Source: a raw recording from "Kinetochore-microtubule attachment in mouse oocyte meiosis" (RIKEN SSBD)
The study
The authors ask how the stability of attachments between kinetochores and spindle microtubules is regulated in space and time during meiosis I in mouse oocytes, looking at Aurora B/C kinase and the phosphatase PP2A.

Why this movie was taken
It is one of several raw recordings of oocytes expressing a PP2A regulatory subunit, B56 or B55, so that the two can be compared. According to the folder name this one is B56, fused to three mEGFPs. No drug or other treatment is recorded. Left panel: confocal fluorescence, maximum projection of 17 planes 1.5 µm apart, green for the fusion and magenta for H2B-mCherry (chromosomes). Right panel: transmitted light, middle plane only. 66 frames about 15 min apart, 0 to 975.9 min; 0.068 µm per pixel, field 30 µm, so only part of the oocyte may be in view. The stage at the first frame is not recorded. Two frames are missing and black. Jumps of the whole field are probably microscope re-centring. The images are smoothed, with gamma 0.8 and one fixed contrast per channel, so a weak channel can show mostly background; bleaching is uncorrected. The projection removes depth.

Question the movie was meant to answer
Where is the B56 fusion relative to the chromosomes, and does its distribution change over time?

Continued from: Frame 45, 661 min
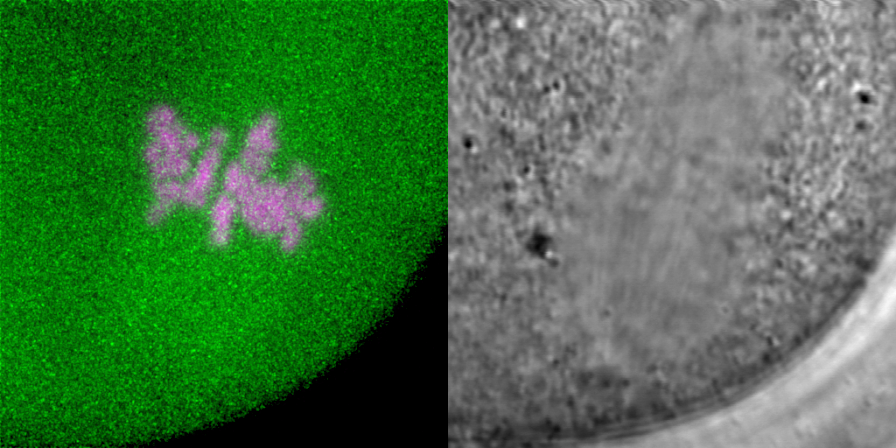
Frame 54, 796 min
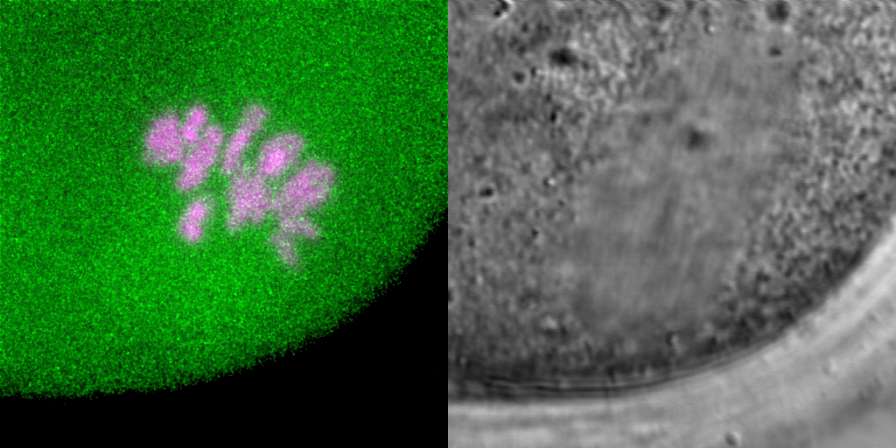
The egg's metaphase II plate is losing and regaining chromosomes. The plate is compact until 706 min. By 721 min one small body lies just outside it on the inner side, and two are trailing off its cortex-facing edge. By 736-751 min one sits almost 5 µm clear of the plate, 9-10 µm from its midplane toward the inner pole, and another stands off the cortical side. The inner stray is no longer visible at 781 min and has probably returned. The cortical one, round at 751 min, becomes a bent body nearly 4 µm long at 781 min and almost rejoins the plate by 796 min, perhaps pulled at one kinetochore. Another chromosome now edges outward nearby.

Unstable kinetochore attachments would explain these excursions, though kinetochores and microtubules are unlabelled. They are large: in other mouse eggs, centromeres of normally segregating chromosomes stay within about 2 µm of the metaphase II equator (PMC6680117). The egg would be expected to hold its sister chromatids together here, since cytostatic factor arrests it in metaphase II until fertilisation.

The plate moves about 2 µm closer to the membrane. B56 dims until about 736 min and is much brighter by 781 min, still slightly higher in the cortex-facing half, without foci even on strays.

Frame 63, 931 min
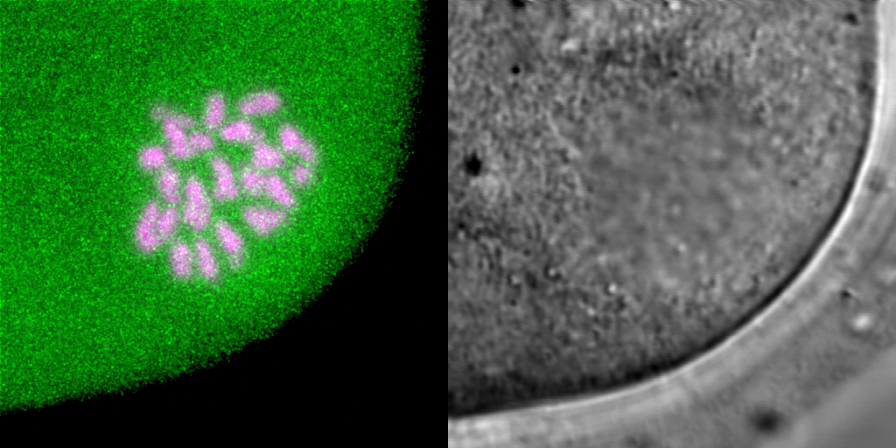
The egg has turned its metaphase II spindle from roughly side-on to nearly end-on, so its plate now appears as a disc rather than a band. Through 856 min the H2B-marked chromosomes keep their band, and fibre-like striations still cross it. By 871 min the band opens, and by 886-931 min it is a disc about 12-13 µm across, its striations replaced by a fine granular texture. The oocyte's contour shifts too, so the whole cell may have rolled.

Roughly 20 bodies stay in one set, giving no sign of anaphase. That matches the 20 chromosomes, each a pair of sister chromatids, that an egg keeps after the first division.

The cortical stray stays extended at 811 min and has rejoined by 841 min. Another chromosome then stands about 2 µm clear of the inner side and remains outside at 856 min, 7-8 µm from the plate's midplane, before the view turns. Later strays could be hidden along the line of sight, so full alignment is unproven.

B56 dips by 826 min, brightens by 871 min, then falls modestly, still without centromere foci in this clearer view. Over the chromosomes it is now about as bright as between them, no longer slightly dimmer.

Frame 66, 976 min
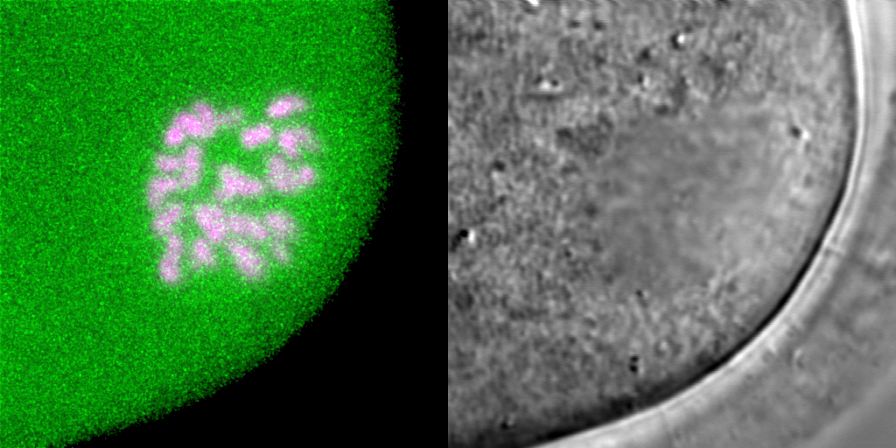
The egg ends the recording in metaphase II, still shuffling chromosomes within one plate rather than separating two sets. The disc keeps its 11-13 µm width and roughly 20 bodies, but neighbours regroup. Gaps open across the middle by 961 min, and by 976 min several bodies overlap in a chain along the inner edge. Kinetochore pulling and small spindle tilts probably both contribute. The granule-poor spindle zone now reaches further toward the nearest cortex, which fits such a tilt, while the plate's edge lies perhaps 1 µm closer to the membrane.

No second anaphase follows in the 9 h after the first. An unfertilised mouse egg is expected to wait in metaphase II, held by cytostatic factor, so this is normal arrest rather than delay, although no arrest marker is imaged here.

B56 brightens slightly by 976 min, most around the plate and toward the cortex. Across the movie it goes from nuclear exclusion to weak spindle-region enrichment, plus a bright patch after the first division, without resolved chromosome foci. High cytoplasmic fusion signal in the projection could hide a small kinetochore or centromere pool.

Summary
A mouse oocyte completes meiosis I and arrests in metaphase II; its spindles are unlabelled. The germinal vesicle was intact at 0 min and broke down between 15 and 30 min. Condensed chromosomes gathered into one mass, then spread by 90-135 min into a prometaphase belt about 20 µm across, probably around a ball of microtubules. From 165 min bivalents moved into its centre, and by 240-300 min about 20 bodies formed a loose plate. Some stretched and recoiled, probably under kinetochore tension. Between 420 and 435 min, about 6.5-7 h after breakdown, homologues separated into two sets; the kept set held a little under half the earlier H2B signal. It compacted by 465 min, scattered at 525-540 min and re-formed a plate by 556 min on a second spindle. That plate neared the cortex, lost and regained strays until at least 856 min, and turned nearly end-on. At 976 min about 20 chromosomes were still in metaphase II. No polar body was seen whole.

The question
The movie answers this partly. B56 is largely kept out of the nucleus at 0 min, then surrounds the chromosomes from 30 min. Until 405 min it is diffuse, higher in the spindle region than in the cytoplasm, and about 5% dimmer over the bivalents than beside them. By the end it is about equal over and between the chromosomes. I see no distinct chromosome, kinetochore or centromere foci. The spindle-region excess is not specific to B56: two B55 oocytes show it too, and two other B56 oocytes show lower signal around the chromosomes for part of meiosis I. The one bright local signal is a patch 3-4 µm long on the presumed polar-body side, from about 465 to 571 min, probably midbody. Overall brightness falls, fluctuates and is strongest late, but depth, imaging and expression are confounded. Noise, projection and bright cytoplasm could hide a small pool, so absence of B56 from kinetochores is not shown.

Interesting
1. Bivalents enter the belt from one side (165-210 min) while the opposite arc stays nearly in place. Microtubules may be asymmetric, or attachments may mature unevenly; tilt alone seems unlikely. Confidence is moderate. Three-dimensional kinetochore tracking with labelled microtubules would test this.

2. Chromosomes repeatedly leave and rejoin the metaphase II plate (571-856 min), up to 10 µm from its midplane, against about 2 µm for centromeres of normally segregating chromosomes in other mouse eggs (PMC6680117). Attachments may be unstable, perhaps because extra B56 disturbs the kinase-phosphatase balance, or from light damage. The excursions are fairly certain, the cause is not. Compare uninjected, B55 and phosphatase-binding-mutant B56 oocytes, with cold-stable microtubule staining.

3. B56 may collect at the meiotic midbody. Two companion B56 oocytes show a bright crescent or ring after anaphase I, and I found none in two B55 oocytes. Mouse meiotic midbodies have a ring and a cap (PMC10654508). Confidence is moderate; autofluorescence is not excluded. Co-imaging with MKLP1, an uninjected control and antibody staining of endogenous B56 would test it.

